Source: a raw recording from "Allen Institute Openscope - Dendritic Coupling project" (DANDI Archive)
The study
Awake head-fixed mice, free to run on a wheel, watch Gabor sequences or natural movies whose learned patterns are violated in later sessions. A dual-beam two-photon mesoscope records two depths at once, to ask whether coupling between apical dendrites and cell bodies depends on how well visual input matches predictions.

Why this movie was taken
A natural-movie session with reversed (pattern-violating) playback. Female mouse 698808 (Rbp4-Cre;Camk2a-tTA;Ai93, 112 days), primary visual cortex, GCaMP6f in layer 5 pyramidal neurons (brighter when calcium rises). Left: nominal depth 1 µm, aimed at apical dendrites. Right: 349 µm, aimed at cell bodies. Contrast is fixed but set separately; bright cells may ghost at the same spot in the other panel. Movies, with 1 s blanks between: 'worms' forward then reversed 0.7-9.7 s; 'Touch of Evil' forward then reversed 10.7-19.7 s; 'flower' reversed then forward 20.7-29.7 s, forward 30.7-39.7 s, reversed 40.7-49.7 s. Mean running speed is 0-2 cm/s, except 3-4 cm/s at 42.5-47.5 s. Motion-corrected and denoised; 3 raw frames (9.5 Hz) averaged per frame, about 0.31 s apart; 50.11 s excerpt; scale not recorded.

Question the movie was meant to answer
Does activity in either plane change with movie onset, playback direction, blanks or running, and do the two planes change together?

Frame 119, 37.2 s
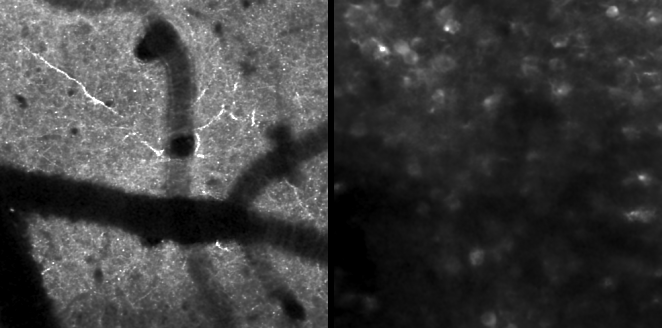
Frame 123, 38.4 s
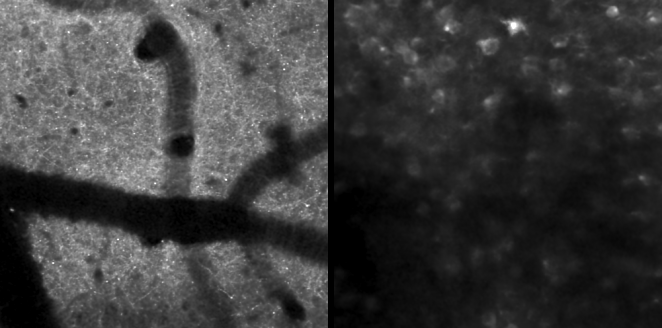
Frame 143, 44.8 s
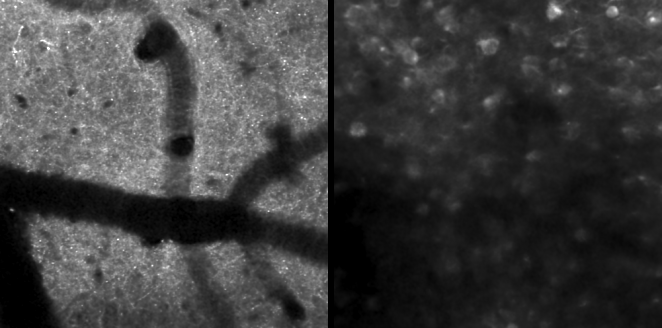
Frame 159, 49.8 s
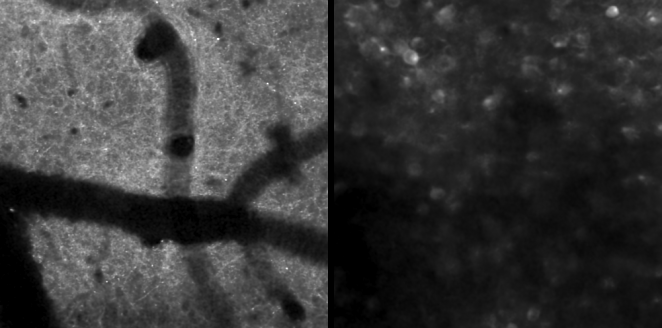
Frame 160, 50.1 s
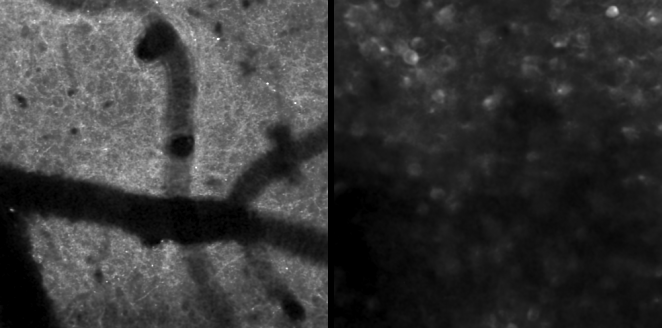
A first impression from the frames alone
A thin deep process lights in the same frame as the wavy tuft process, nearly beneath it. Notes 18 says the wavy process fired alone at 42.9 s. The frames show that a short, thin process in the deep plane, dark at 41.3 s and dark again at 44.1 s, is bright in the same frame. A few short branches at the field edge are lit too. The deep process lies next to one end of the wavy process rather than at exactly the same spot, and its shape differs, so a simple ghost is possible but not obvious. If real, it could be an apical or oblique dendrite of the same neuron about 350 µm below its tuft, which would be a rare direct view of soma-side dendrite and tuft active together with no flaring soma between them. One coincidence cannot prove identity.

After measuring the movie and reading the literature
Deep and surface processes overlap once, probably by chance
A surface dendrite and a thin process about 350 micrometres below it were briefly bright together once, but the deep one rose about half a second earlier and stayed dark in the surface dendrite's three other large events, so they are probably parts of different neurons.

What cannot be tested comes first: whether two processes belong to one neuron needs tracing through a z-stack and traces over the full session. Neither was available, so identity is judged from four surface events.

The first reader saw, in a still at 42.9 s, a wavy tuft process and a thin deep process both bright, and suggested one layer 5 neuron seen at two depths. Both are real calcium transients, 25 and 62 MAD, in well-registered frames. They do not light in the same frame. The deep process is rising by frame 135 and peaks at 136, when the wavy one is still at baseline; the wavy one appears at 137 and peaks at 138. Half-rise differs by 0.55 s. The still caught one event near its end and the other near its start.

A ghost is very unlikely: neither process shows in the other plane's same pixels at its peak, and leakage is a few percent overall, up to 14% in one cell.

The lag does not settle identity, since offsets up to 1 s between compartments of one layer 5 cell have been reported (PMC6974354). Independent firing, which the first reader named as the refuting test, is more telling. The deep process is silent in 3 of 4 large wavy events: frames 75 and 94 here and one in the same field eight days later. A shape fit that tolerates background brightening finds 0.013 and -0.009 of the deep event at frames 75 and 94, and recovers an injected 10% copy. The weak deep event in the later movie has no wavy partner. A third session was silent and uninformative.

Some measurements lean the other way. The pair-specific shift test is borderline (9 of 145 shifts as good, 6%). Nearby coincidences across the field exceed chance at the lower detection threshold and weakly at the higher, so these planes do share some activity or leakage. Outside the event the pair is uncorrelated, and it was chosen afterwards from about 200 detected events per plane. Nine other deep sites peak in frames 134-135, and distant surface branches match the deep timing better (r up to 0.84).

Averaging three raw frames, and choosing stills, made the two onsets look simultaneous; they cannot have made the separate events. Denoising might smear onsets and was not tested on raw data. Projection is not involved, but depth blur leaves open whether the deep object is a dendrite or a soma edge. A 50 s excerpt limits the counts.

Timing and misses are seen; different cells and chance are inferred. Nearest known work, PMC6974354, already covers coupling in identified cells, and nothing new is established here.

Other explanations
1. Same neuron, deep dendrite or trunk leading its tuft; about 10%. For: nearness, overlap, 6% shift test, and coincident events offset by up to 1 s in PMC6974354. Against: 3 of 4 wavy events with no deep signal. PMC6974354 found almost all distal events in proximal compartments, so tuft-only firing is the unexpected direction. A local branch event, or a deep side branch not invaded by the cell's spikes, could evade this.
2. Deep process belongs with other tuft branches; about 5%. Upper-left surface branches 110-190 px away match its timing (r 0.76-0.84, peak frame 136), but most have only this one large event: also one coincidence found afterwards.
3. Optical ghost; about 2%. Deep-to-surface gain about 3% overall, -2% to 14% across eight cells; surface-to-deep about 1.4%. At the deep peak the surface signal in its pixels is -9; at the wavy peak the deep plane in its pixels is 1. Place, shape and timing differ.
4. Motion or denoising; about 1%. Jitter at most 0.1 px; denoiser smear was not tested directly on raw frames, but the separate firing also appears in rec_15985833, described as motion-corrected only.

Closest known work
PMC6974354 (opened, passages), Francioni et al. 2019, nearest: awake mouse V1 layer 5, GCaMP6s, soma, trunk and tuft of individual identified neurons. Almost all tuft events visible in the soma, about 40% of somatic events not reaching the tuft, about 3% of events branch-specific, offsets up to 1 s. Same: area, layer, two-depth comparison. Differs: there compartments were assigned to one neuron; here labelling is dense and identity unknown. Left as new: nothing established.
PMC10860604 (opened, passages): same project family; compartments not from the same neurons.
PMC10192216 (abstract only): dataset of that earlier study.
PMC13537764 (abstract only): tuft and soma encoding in frontal layer 5 neurons; no such pair in the abstract.

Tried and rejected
Ghost at zero or shifted offset: rejected. A deep partner common to all three wavy events: none convincing; the best site (x 113, y 29) has minimum z 3.8 and is often active, the top-correlated sites (r 0.63-0.67) are weak or absent in at least one event. Plain ring subtraction as the miss test: replaced by shape fitting because the ring brightens. Pixel bootstrap of the lag (0.57-0.59 s): ignores frame sampling and ring subtraction, does not contain the 0.55 s estimate; not used. Full-session traces and z-stack: cannot be run here.

